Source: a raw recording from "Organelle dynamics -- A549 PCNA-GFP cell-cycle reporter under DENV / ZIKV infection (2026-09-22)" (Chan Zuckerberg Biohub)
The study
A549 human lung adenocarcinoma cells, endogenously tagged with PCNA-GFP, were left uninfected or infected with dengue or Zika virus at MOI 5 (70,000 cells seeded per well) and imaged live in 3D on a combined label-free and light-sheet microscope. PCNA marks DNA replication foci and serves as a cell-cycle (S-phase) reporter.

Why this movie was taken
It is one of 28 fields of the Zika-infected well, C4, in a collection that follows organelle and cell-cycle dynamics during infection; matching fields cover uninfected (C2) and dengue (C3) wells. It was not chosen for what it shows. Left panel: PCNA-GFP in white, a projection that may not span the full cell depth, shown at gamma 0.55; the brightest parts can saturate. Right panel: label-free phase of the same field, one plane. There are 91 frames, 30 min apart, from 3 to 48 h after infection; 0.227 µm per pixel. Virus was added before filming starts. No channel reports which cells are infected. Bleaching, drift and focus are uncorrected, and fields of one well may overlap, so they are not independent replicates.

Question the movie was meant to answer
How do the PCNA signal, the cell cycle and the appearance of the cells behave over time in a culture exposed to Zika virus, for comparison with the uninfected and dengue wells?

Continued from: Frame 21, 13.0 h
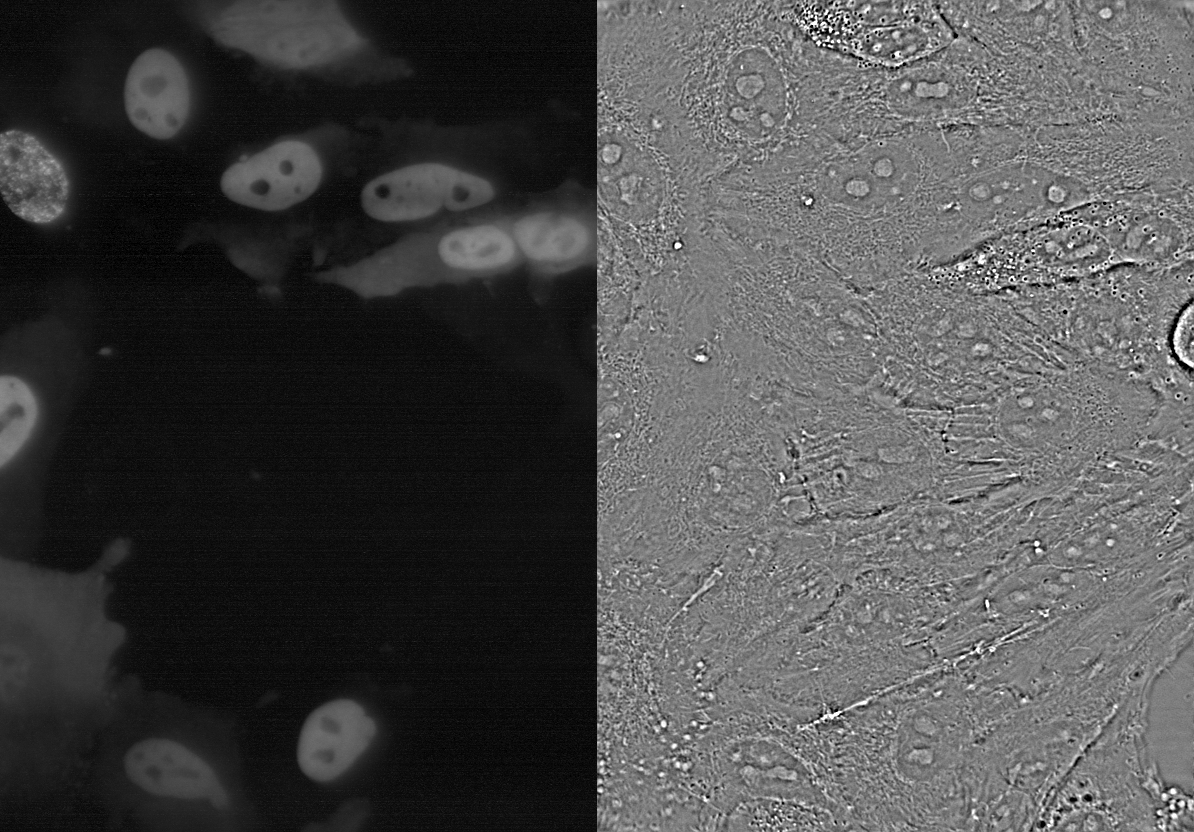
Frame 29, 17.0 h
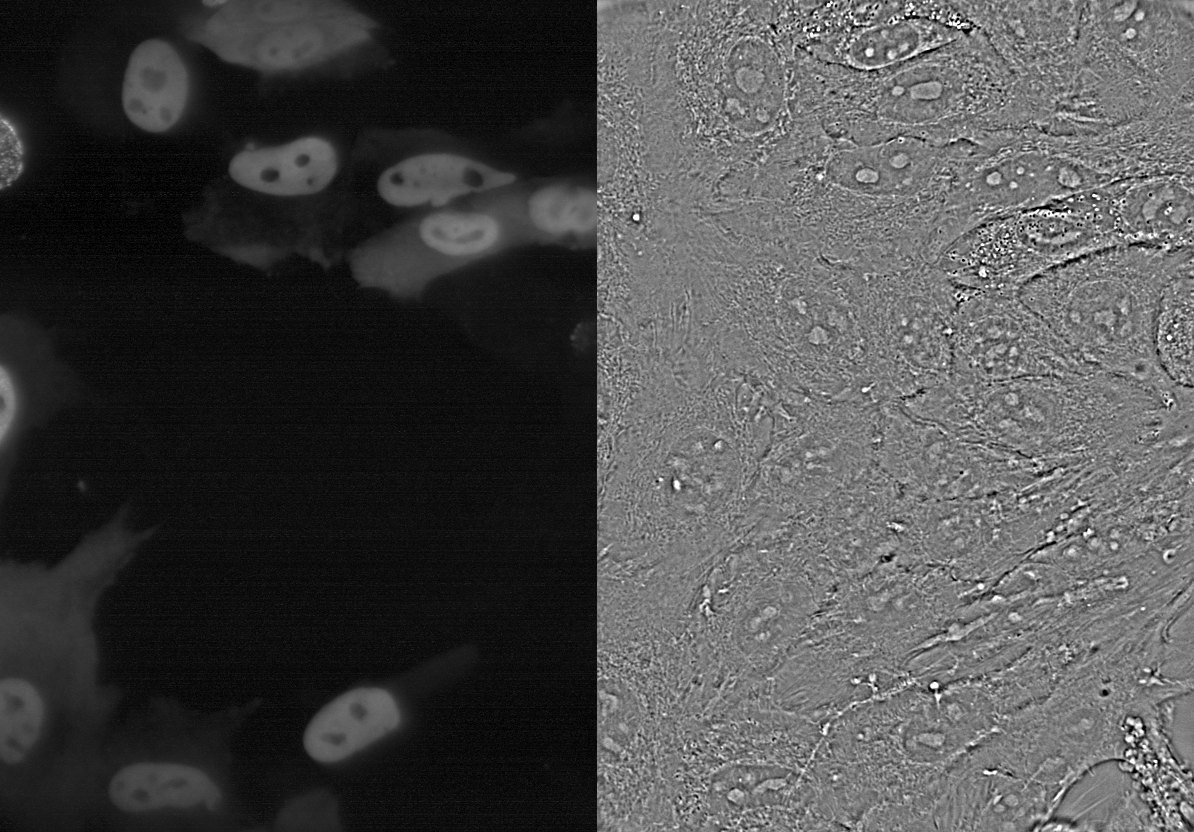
The PCNA-poor cells of the centre are dividing, although the reporter cannot stage them. One contracts on retraction fibres by 14.5 h with its nucleoli gone and coarse chromatin at its middle, pinches into an hourglass at 15 h and has respread by 15.5 h. At 16 h a neighbour shows the same waist between two separate chromatin bands, while a third holds a central chromatin plate; by 17–17.5 h nucleoli are back in the new cells. Nucleolar loss, paired chromatin and a waist fit mitosis and cytokinesis better than passive contraction. The rounded cell at the right edge has flattened in place by 13.5 h, still carrying the same bright granules, so it did not detach and probably also passed through mitosis.

The lower-left cell that went through mitosis is rebuilding an interphase nucleus. PCNA there equals the cytoplasm at 13 h, becomes clear by 15 h, and at 17 h is roughly twice as concentrated, with dark nucleoli. This fits a re-formed envelope importing PCNA over hours and a cell probably in G1. No sister is visible, so its division is still unproven.

The upper-left cell is still replicating about 9 h after its foci appeared. At 17 h, distinct clusters and a bright rim fit mid to late S, though much of the nucleus has left the field.

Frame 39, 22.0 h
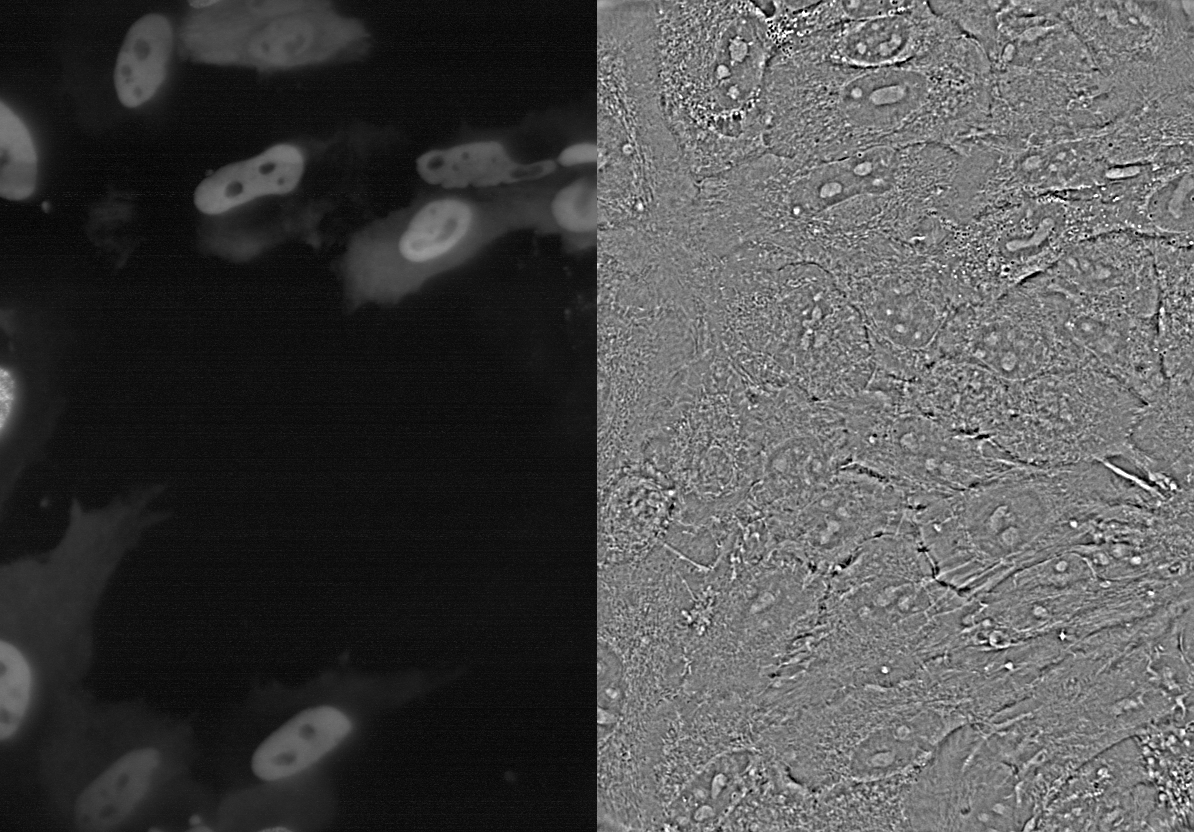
The upper-left cell finishes replication and enters G2. Its coarse PCNA foci are still visible at 19.5 h but have dispersed by 20 h, and its nucleus stays smooth through 22 h, about 12 h after foci appeared. Completion of the ordered sequence makes DNA damage unlikely. Another cell at the left edge probably enters S phase: its PCNA becomes speckled by 18 h and remains so, though much of its nucleus is outside the field. The post-mitotic cell keeps a smooth, now brighter nucleus, consistent with G1 and continued import.

PCNA-poor cells keep dividing as well. One on the right becomes a sphere at 18.5 h and is replaced by 19 h with two flat, granular cells that share a border. Another, on the left, loses its nucleoli and shows condensed chromatin at 20.5 h, contracts into a spindle at 21 h, and pinches into two connected bodies at 21.5 h; by 22 h both are flat, and nuclei are re-forming. Cytokinesis explains this better than stress.

In the upper-right cell, the nucleus narrows into a lobed, tapered shape with dimmer PCNA. Squeezing by crawling neighbours could do this; Zika-remodelled ER can also indent nuclei in other cells, but infection here is unknown.

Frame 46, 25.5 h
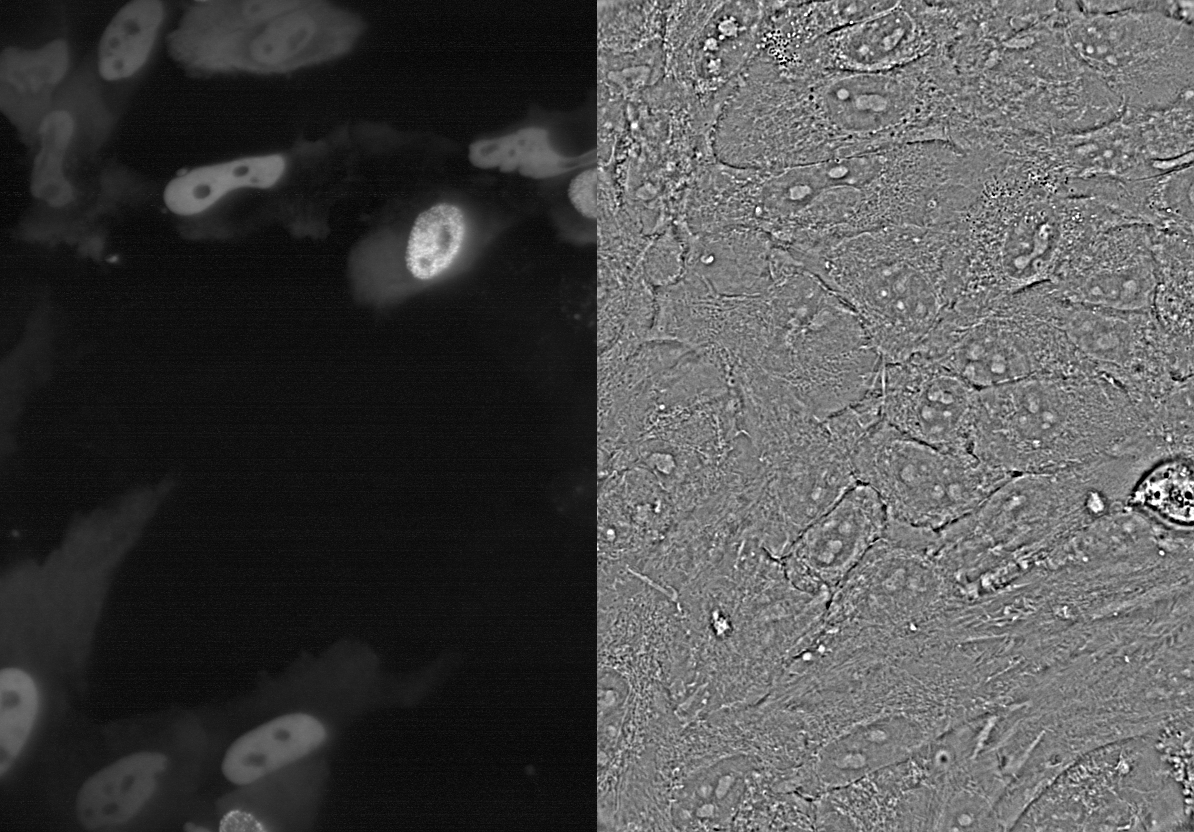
The upper-left cell completes the cycle followed here: its G2 nucleus gives way by 22.5 h to a large body of uniform PCNA, as expected once the nuclear envelope opens. By 23 h there are two PCNA-containing bodies, and by 24 h two flattened daughters with faint nuclei. Mitosis began within about 2.5 h of the last replication foci dispersing, and both PCNA-containing daughters are in view, unlike for the lower-left cell. At 25.5 h their nuclei are dim but brighter than the cytoplasm, so import has begun while total PCNA is low; one is elongated and constricted.

Two right-hand cells enter S phase. In one, sparse foci at 22.5 h spread through the inner nucleus by 23 h and stay dense as its nuclear signal brightens, consistent with clamps loading onto DNA. The right-edge nucleus is speckled by 23 h. Replication and division thus continue at 25.5 h, in cells of unknown infection status.

A PCNA-poor cell at the right edge becomes a mass of vacuole-like granules by 23.5 h and is a rounded body with detached fragments by 24.5 h, staying round through 25.5 h. Death is likelier than mitosis, which took an hour or so in its neighbours, but its cause is unknown.

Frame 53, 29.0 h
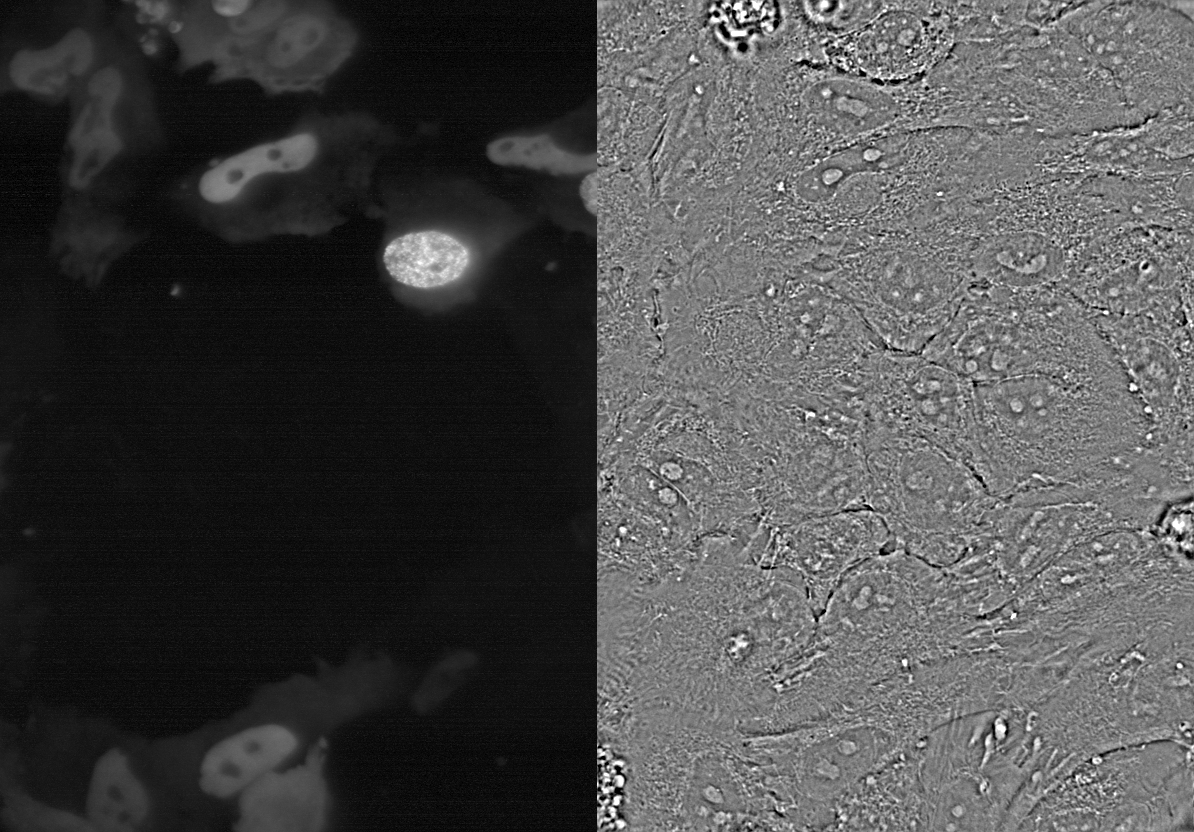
Replication and division continue in the Zika-exposed well, but several PCNA-positive cells now probably die. At the top left, a smooth nucleus seen through 27.5 h is replaced by 28 h by a refractile, blebbed ball with PCNA-containing fragments, suggesting apoptosis. By 28.5 h one of two adjoining nuclei at the top gives way to bright rounded bodies, and by 29 h the post-mitotic cell at the lower-left edge is replaced by a blebbed body. Virus, stress or ordinary turnover could each cause this. The right-edge cell is still rounded after 5 h, which strengthens death over mitosis.

The right-hand cell remains in S phase about 6 h after its foci appeared. They are still dense in a larger, brighter nucleus, with coarser clusters by 28–29 h that suggest progress toward mid S.

A cell at the bottom edge finishes replication: its foci form large late-S clusters at 27 h and are gone by 27.5 h. A rounded margin appears at 28.5 h, then a broad, spiky body with uniform PCNA at 29 h. This fits a G2 of about an hour and mitosis, although daughters are not visible. The upper-left daughters remain dim, but their nuclei hold two to three times more PCNA than the cytoplasm, so low total PCNA, not failed import, explains it.

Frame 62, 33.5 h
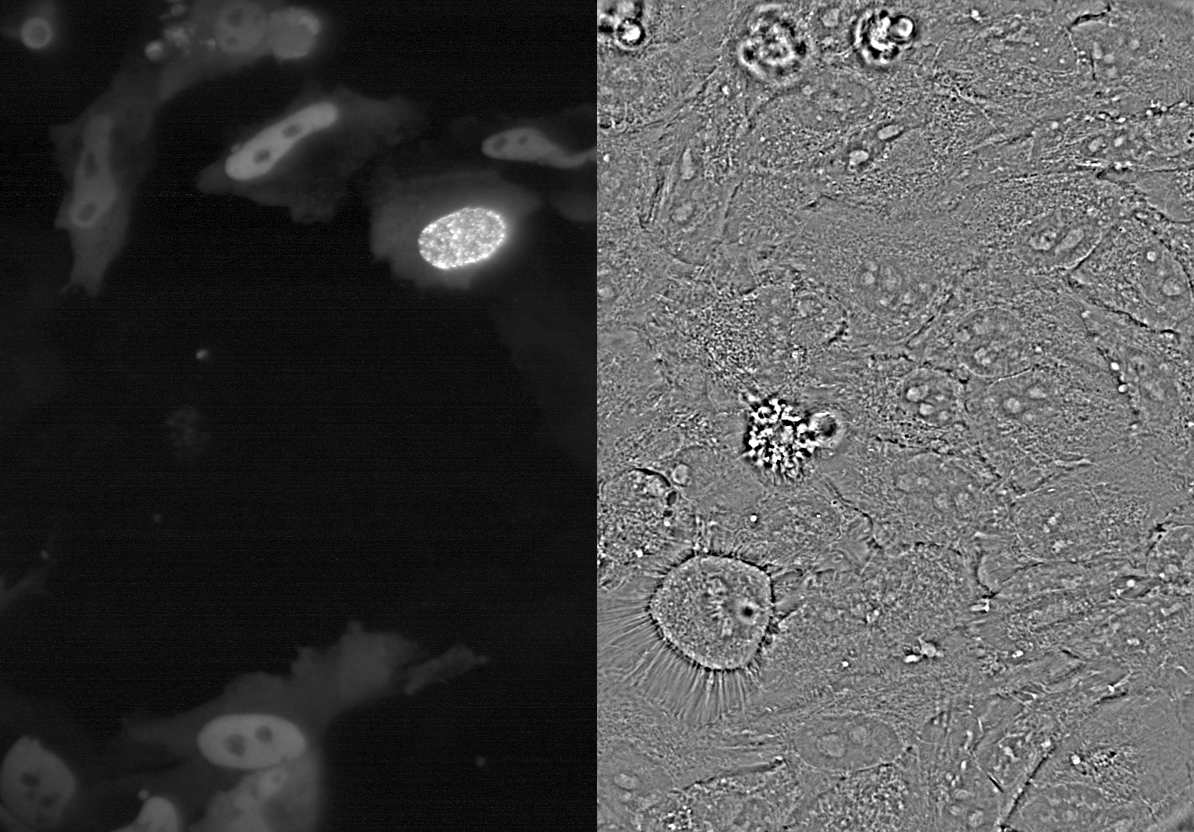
Cell loss is becoming more frequent in the Zika-exposed well. The spread PCNA-positive cell at the top is still flat at 29.5 h and by 30 h has contracted into a cluster of refractile blebs with rounded PCNA-containing bodies, which fits apoptosis. One dim upper-left daughter is replaced by PCNA-containing balls by 30.5 h, so it probably also died; its elongated sister remains attached. A blebbed, granular body appears over the centre by 33.5 h, either an abruptly dying cell or one that drifted in. Viral death is plausible at this time, but a single exposed field cannot separate it from turnover or imaging stress.

PCNA-poor cells meanwhile keep entering mitosis. One shows a chromatin plate at 30.5 h before contracting at 31 h, others round up without nucleoli at 31.5 and 32 h and flatten again within half an hour, and another at 33.5 h is held on retraction fibres with chromatin gathered at its middle.

The right-hand cell keeps replicating: its foci sharpen into brighter clusters and a rim, indicating mid to late S over 10 h after onset. The bottom cell flattens, and from about 31 h a small, lobed nucleus slowly regains PCNA, with a second PCNA-positive cell, perhaps its sister, at the bottom edge.

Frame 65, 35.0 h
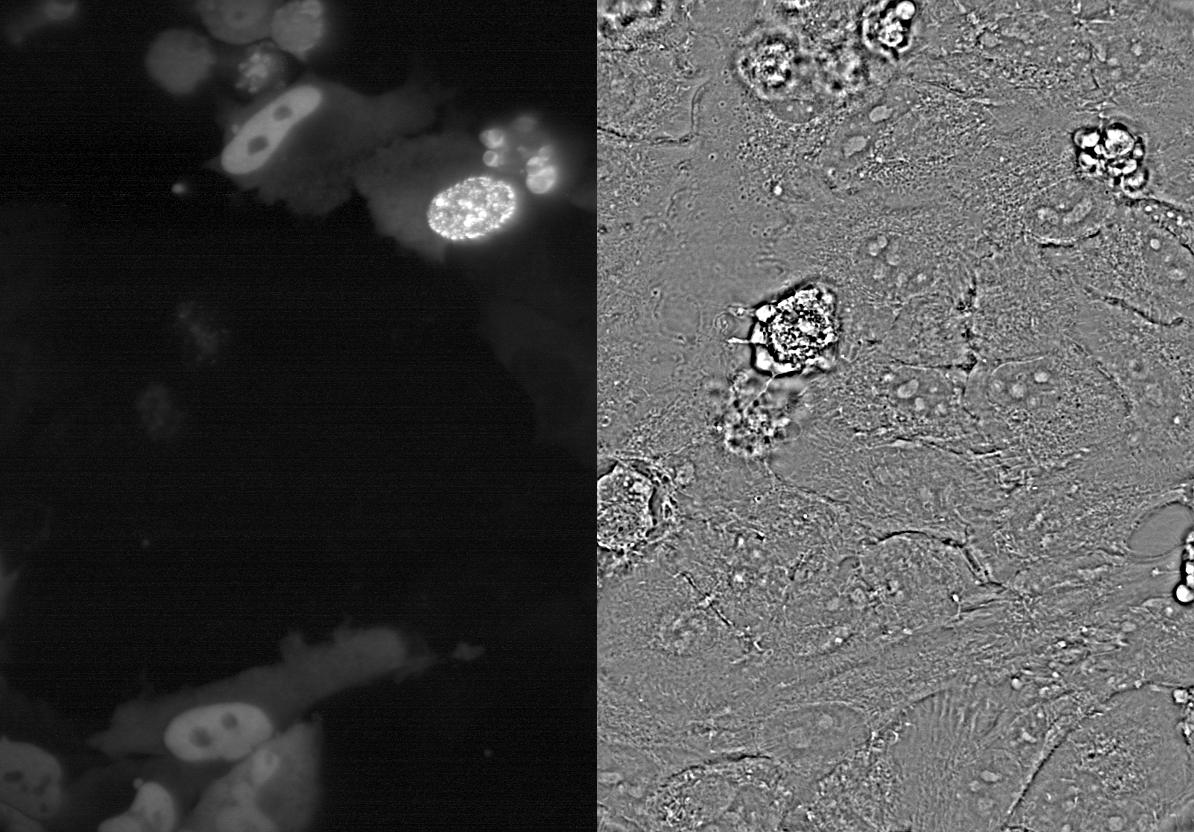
Several cells in the Zika-exposed well are now dying abruptly. The upper-right PCNA-positive cell, the one with the tapered nucleus, is intact at 34 h, but by 34.5 h it has broken into rounded PCNA-containing bodies, which shrink and brighten by 35 h. This fits the rapid execution phase of apoptosis. The elongated upper-left daughter loses its spread form between 33.5 and 34 h and leaves bare substrate; a smooth PCNA-containing ball nearby at the top may be its remains. In the centre, a granular PCNA-poor cell collapses onto retraction fibres and blebs, so at least this death occurred in place. Late viral cytopathic effect is plausible, but infection is unmarked and imaging stress remains possible.

The PCNA-poor cell that rounded at 33.5 h has divided. It is flat by 34 h, a new border crosses it at 34.5–35 h, and a nucleus is re-forming beside that border. Its mitosis went to completion while neighbours died.

Beside the apoptotic cell, the right-hand cell gathers PCNA into larger clusters, suggesting late S about 12 h after onset. Its replication machinery is still advancing despite death next door.

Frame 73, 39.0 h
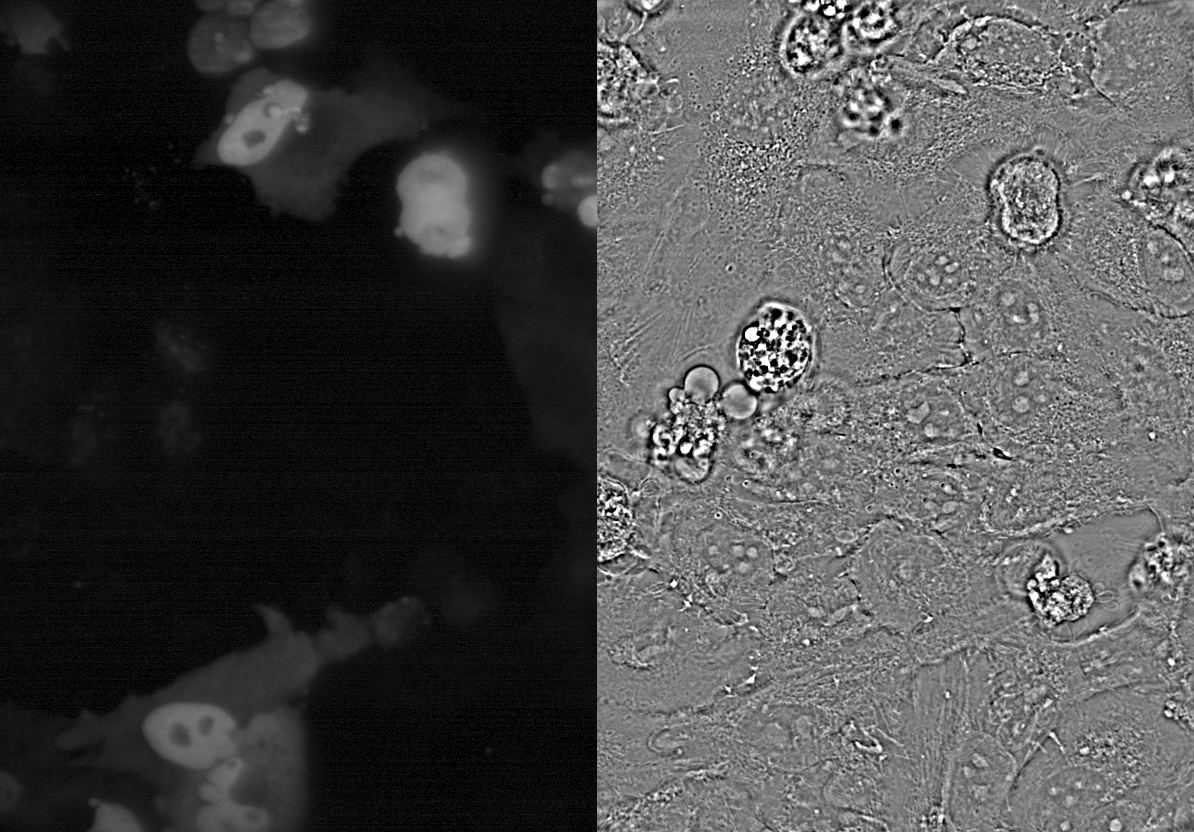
The right-hand cell has finished S phase and is now dividing. Its PCNA clusters thin to a few large late-S foci at 37 h and disperse by 37.5 h, ending roughly 14 h of replication. PCNA fills the cytoplasm by 38.5 h, as expected if the nuclear envelope has opened, so G2 was very short. At 39 h the rounded cell is pinched at its waist, with a PCNA-poor area toward each end: probably separated chromosome sets excluding soluble PCNA during anaphase or telophase. Its infection status is unknown, but death next door did not stop it.

A PCNA-poor cell below the central dying cell also probably divides: it contracts with clumped chromatin at 37 h, rounds at 37.5 h, and by 38 h is flat again, with nucleoli in neighbouring re-formed nuclei by 39 h.

Cell loss continues among PCNA-poor cells. One near the right edge has fragmented by 35.5 h, and its shrunken remains lie beside an enlarged gap. A blebbed body appears left of the centre by 36.5 h and carries large clear blebs by 39 h, suggesting membrane failure late in death. The central dying cell has become a detached-looking, vacuole-filled sphere. Viral killing remains plausible but unproven.

